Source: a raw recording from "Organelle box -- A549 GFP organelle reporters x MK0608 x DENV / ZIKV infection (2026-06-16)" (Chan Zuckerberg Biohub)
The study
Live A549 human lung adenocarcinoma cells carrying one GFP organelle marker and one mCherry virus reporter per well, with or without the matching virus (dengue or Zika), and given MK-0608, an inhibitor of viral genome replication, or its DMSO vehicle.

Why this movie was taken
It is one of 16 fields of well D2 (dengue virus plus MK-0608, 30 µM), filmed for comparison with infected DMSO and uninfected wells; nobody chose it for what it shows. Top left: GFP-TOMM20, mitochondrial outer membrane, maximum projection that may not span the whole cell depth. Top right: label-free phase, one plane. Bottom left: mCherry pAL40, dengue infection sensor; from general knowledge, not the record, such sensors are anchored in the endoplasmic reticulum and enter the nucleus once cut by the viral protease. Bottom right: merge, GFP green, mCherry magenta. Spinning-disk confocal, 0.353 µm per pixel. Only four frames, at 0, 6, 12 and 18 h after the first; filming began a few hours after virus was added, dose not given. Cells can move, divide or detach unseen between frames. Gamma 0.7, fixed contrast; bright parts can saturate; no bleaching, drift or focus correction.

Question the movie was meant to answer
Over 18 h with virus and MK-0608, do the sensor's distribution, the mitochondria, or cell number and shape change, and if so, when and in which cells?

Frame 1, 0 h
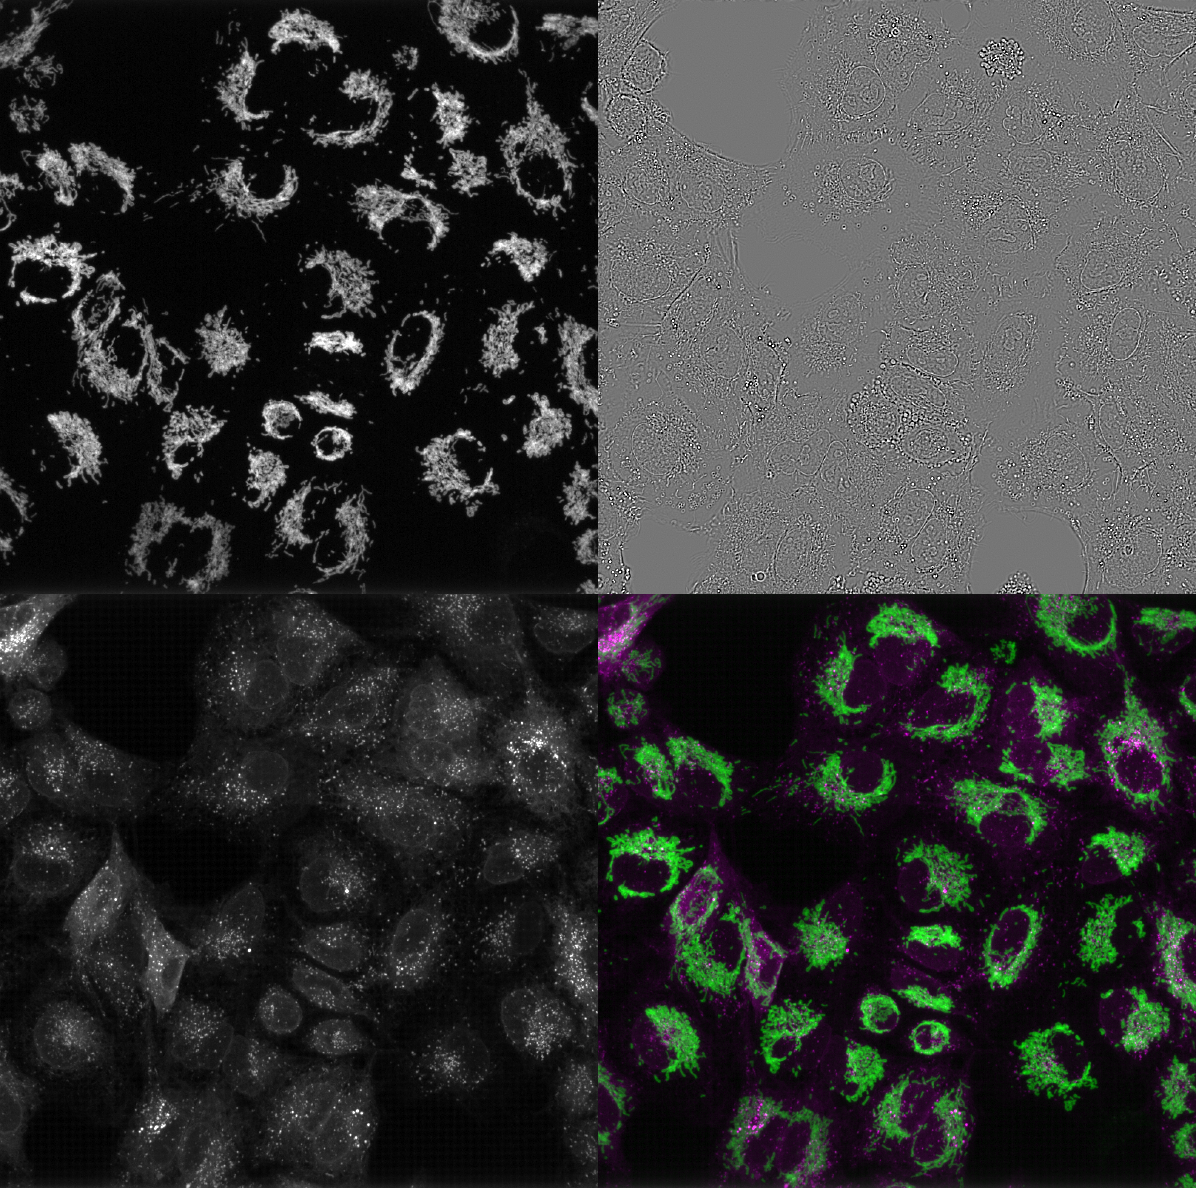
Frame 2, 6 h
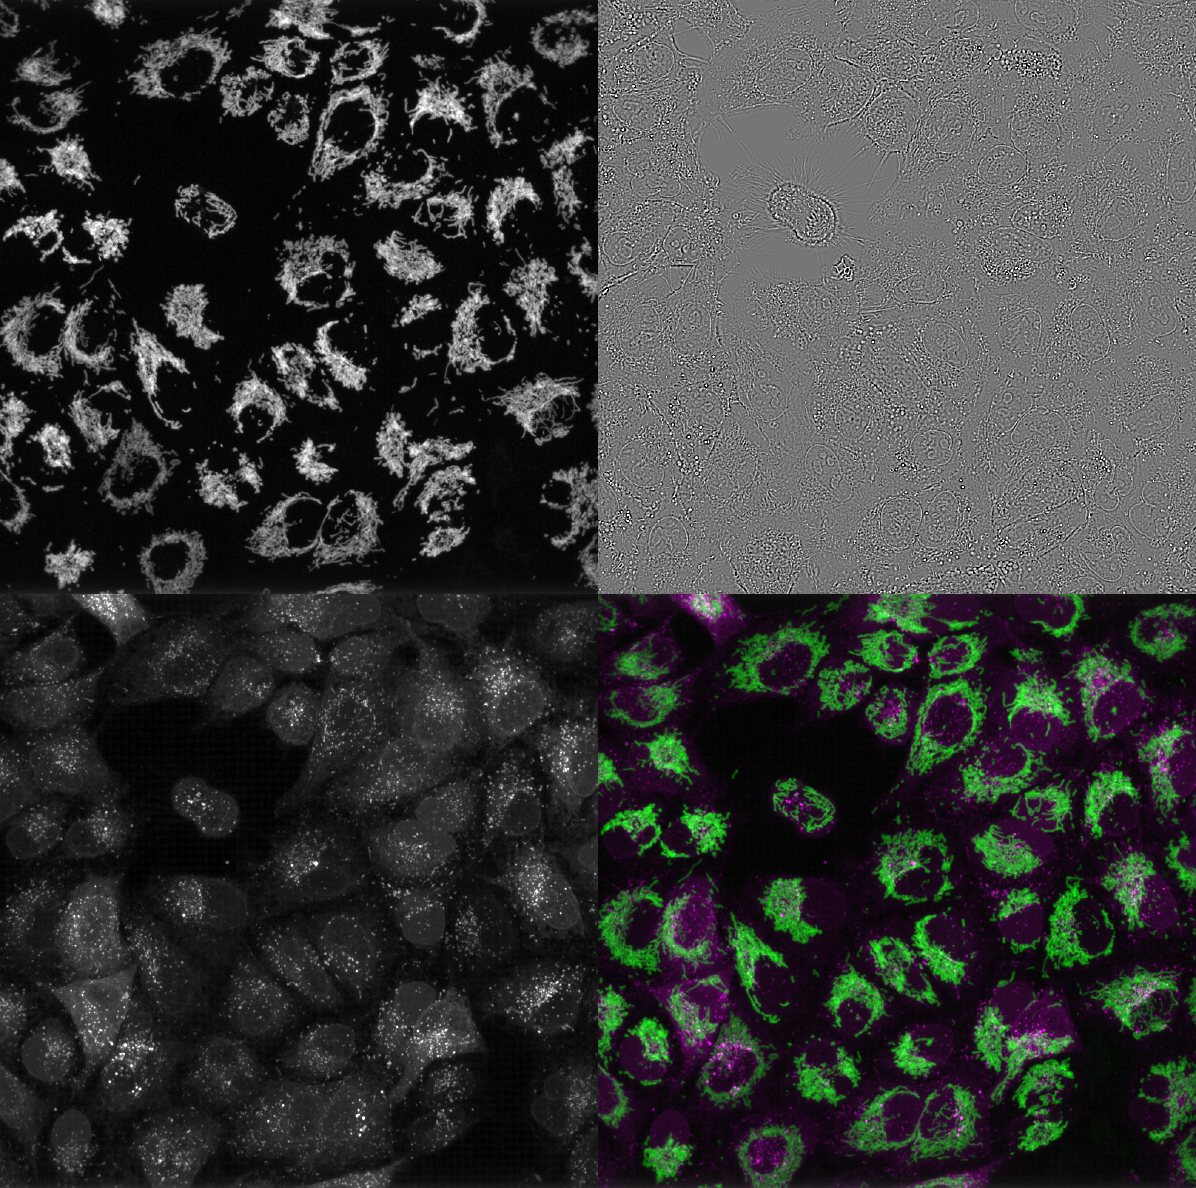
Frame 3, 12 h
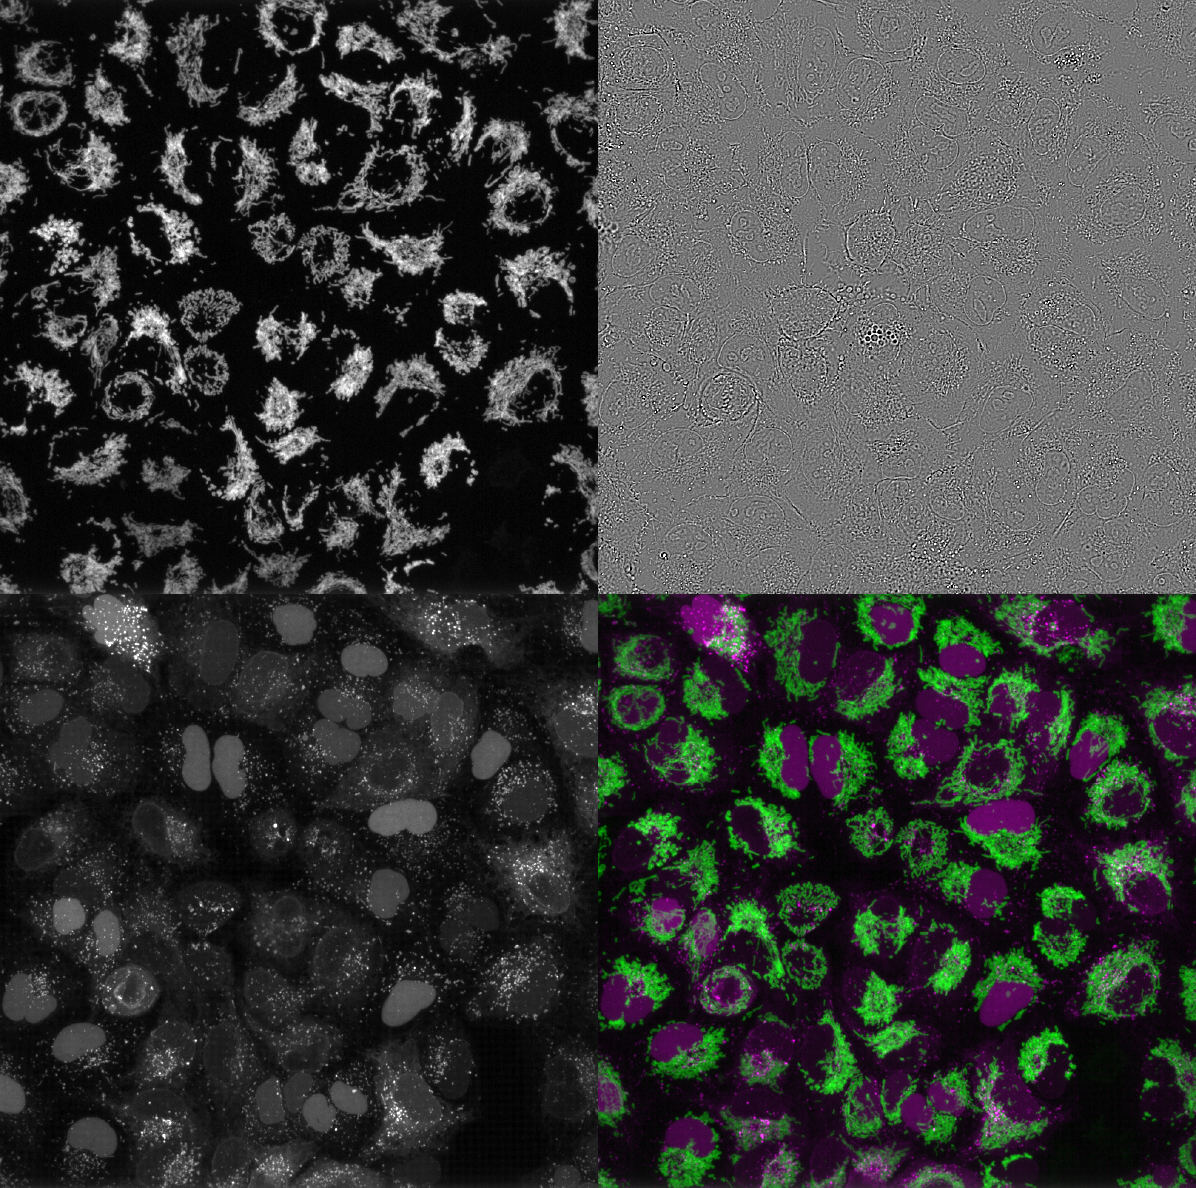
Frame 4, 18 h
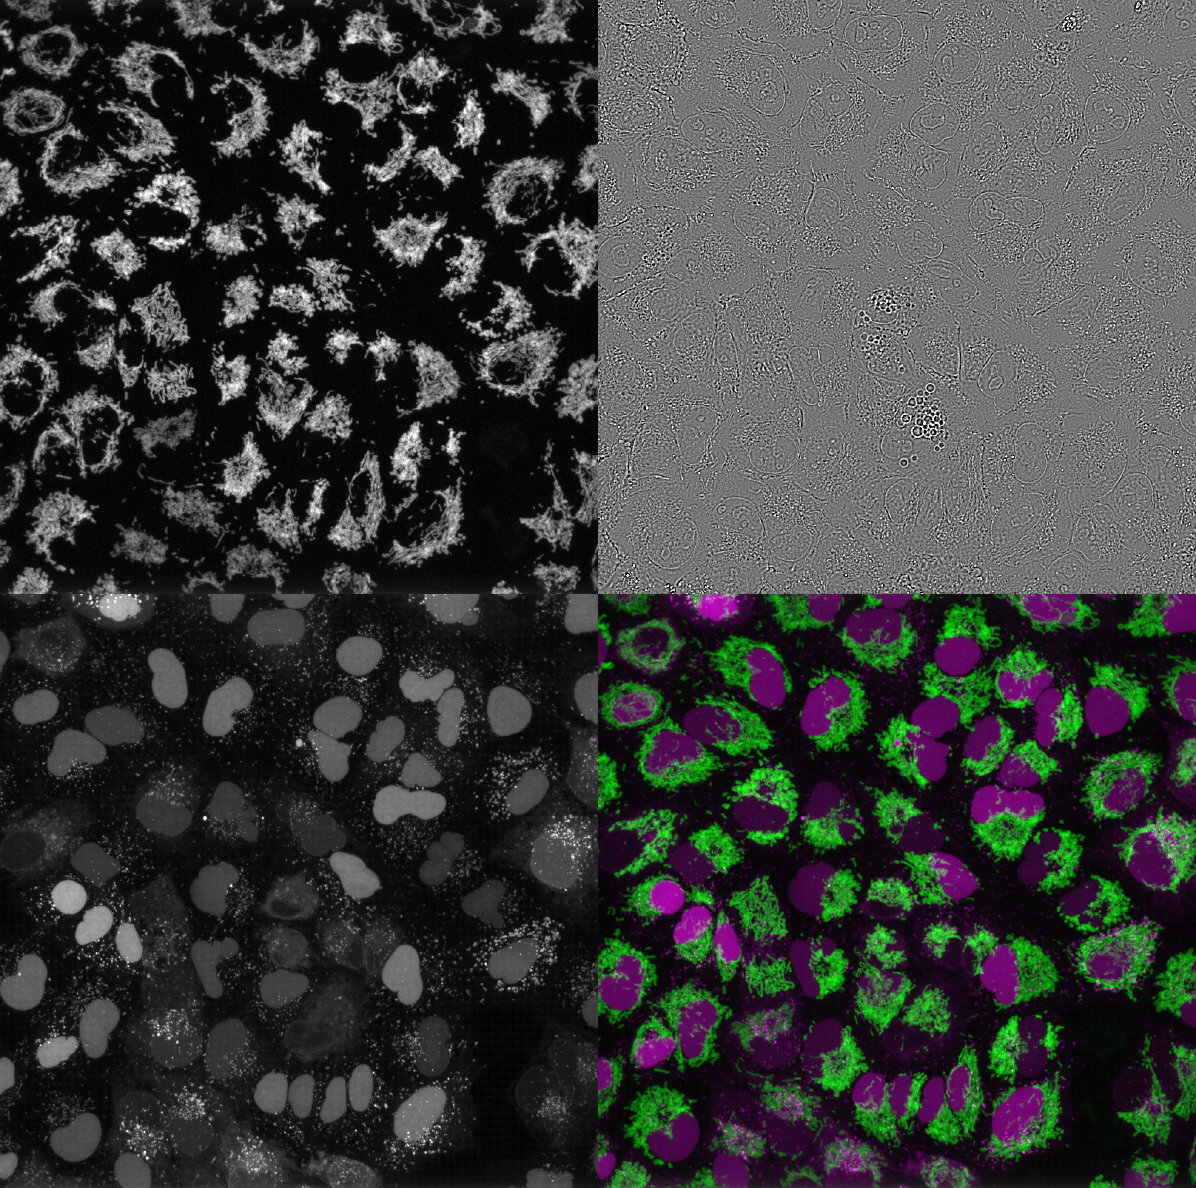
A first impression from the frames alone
Sensor cleavage rises late and broadly, with graded nuclear levels, despite 30 µM MK-0608. Nuclear mCherry is doubtful at 6 h, unmistakable in a minority of cells at 12 h and present in most at 18 h, when nuclei span a wide range of brightness. If only protease from incoming genomes were acting, cutting should begin early and slow as that RNA decays. A rise concentrated in the last interval fits residual replication, slow activation of the nucleoside, or new infections better. Slow accumulation of an irreversible product is still possible, because four time points cannot fix the curve.

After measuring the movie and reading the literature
Antiviral delays dengue sensor switch, not prevents it
In two fields of one well of dengue-infected lung cells given the replication blocker MK-0608, the infection sensor still moved into the nucleus of 76 of 92 cells by 18 hours, but it lagged several hours behind infected cells without the drug.

The cause of the late sensor switch could not be tested here: no viral RNA, no dose series, no replication-dead genome, one well per arm. What follows separates what is seen from what is inferred.

Dengue carries its own protease. The sensor is thought to sit on the endoplasmic reticulum until that protease cuts it and the red part enters the nucleus (general knowledge; same design in PMC9640912).

Seen. In the main field, nuclei with more than twice the diffuse cytoplasmic signal number 1/47 at 6 h, 20/55 at 12 h and 48/62 at 18 h. A second field of the same well gives 4/24, 18/32 and 28/30. Uninfected cells give 1/34, and an automatic count finds essentially none at any time. The switch is therefore infection-dependent, and not projection, bleaching or drug stress. One statement needs correcting: the rise is not concentrated in the last interval; the two intervals contribute about equally in both fields.

The first reader could not see vehicle. Infected vehicle cells are already 104/113 positive at 12 h, against 38/87 with drug. By 18 h drug reaches 76/92. The drug well lags by several hours, roughly 4-7 h by interpolation, and dense and sparse fields both show it. Early timing is less firm: at 6 h the hand measure does not separate D2_9 (4/24) from vehicle (8/51), though the automatic count does.

The wide range of nuclear brightness is real but no wider with drug than in vehicle (CV .38-.43 against .38-.66), and dim nuclei are not left with more cytoplasmic signal than bright ones. Different sensor expression explains this most simply; cells were not tracked, so this is inference.

Why late? Residual replication that is slowed but not stopped is my choice, at about 60 %. The main field loses no cytoplasmic sensor by 6 h, unlike constant or steadily accumulating protease from incoming RNA. But a lagged curve without replication fits the second field about as well, so curve shape is weak evidence. Published EC50s of 5-15 µM make leakiness at 30 µM plausible, while 11 µM almost abolished Zika antigen in the same paper. Incoming-genome translation alone (about 20 %) and a lower virus dose in this one well (about 15 %) remain open. Second-round infection is unlikely.

No paper comes with the record, and searches found none with this sensor under MK-0608. The nearest opened paper, PMC9640912, has the sensor timing without the drug. What is left as new is a lag in one well, which the field would expect of a partly effective antiviral. In these fields the arms differ far more at 12 h (38/87 against 104/113) than at 18 h (76/92 against 56/59), so an 18 h end-point count alone would understate the difference.

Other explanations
1. Translation of incoming genomes alone, product irreversible (about 20 %). For: dose unknown, reporter may be sensitive; a lagged fixed-input curve fits D2_9. Against: no sensor loss in D2_11 by 6 h. Not excluded.
2. Lower effective virus dose or later infection in well D2, not drug action (about 15 %). Also gives a lag. Density is not the reason: dense and sparse fields show the lag (D2_11, D2_9 against C2_11, C2_12). One well per arm, so not excluded.
3. Second-round infection (about 3 %). Against: rise is already 38/87 at 12 h; published spread in A549 at low dose is mostly 36-72 h.
4. Drug stress, bleed-through, bleaching, focus or projection (<2 %). Against: uninfected+drug B2_7 0/14 at 18 h, and only infected wells fill.
5. For graded brightness: different sensor expression per cell rather than graded replication. Seen: spread no smaller in vehicle; among filled nuclei of C2_11 at 18 h the dim and bright halves have the same low cytoplasm (1.73 and 1.73), and in D2_9 at 18 h the dim half has less (1.82 against 2.82), so dim nuclei are not simply half-converted. Untested: starting expression of the same tracked cells. Cells with intermediate N/C at 12 h are probably in transition.

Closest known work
Nearest: PMC9640912 (opened): ER-anchored, NLS-tagged DENV protease reporter in live U2OS; translocation from about 8 h, half maximum about 14 h post infection, none in mock. Same: sensor logic, broad timing of vehicle here. Differs: no polymerase inhibitor, other cells.
PMC4862633 (opened): 7DMA (MK-0608) blocks Zika RNA synthesis that starts at 10-12 h; antigen almost blocked at 11 µM; EC50s of 5-15 µM cited for other flaviviruses. Differs: Zika, no live protease sensor.
PMC4697809 (opened): DENV reporter in A549, heterogeneous onset, later spread. Differs: no nucleoside.
PMC10104377 (opened): DENV replication model; passages read are general.
PMC11271582 (opened): other DENV inhibitor; no matching passage.
PMC5697845 (not opened, abstract): DENV protease-to-nucleus reporter.
Left as new: only the lag of this sensor under 30 µM MK-0608 in A549, in one well.

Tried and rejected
Two segmentations rejected after overlay: local-threshold watershed and component-tree without smoothness filter; both called puncta clusters in uninfected cells as nuclei. One run failed on a software attribute. The strict version gives one false call in 8 uninfected frames but misses lobed, touching nuclei. Hand-placed nuclei give fractions; perinuclear ER or puncta can inflate or lower N/C in single cells, and uninfected fields give 1/34 above 2. After review I ran the missing vehicle and D2_9 hand counts and varied the floor of the fixed-input curves; this weakened the curve-shape argument, so residual replication went from 65 to 60 %. Not hand-counted: C2_12 at 6 and 18 h, uninfected at other times. D2_13, D2_8, B2_8, A2_7 not opened (five-movie limit).

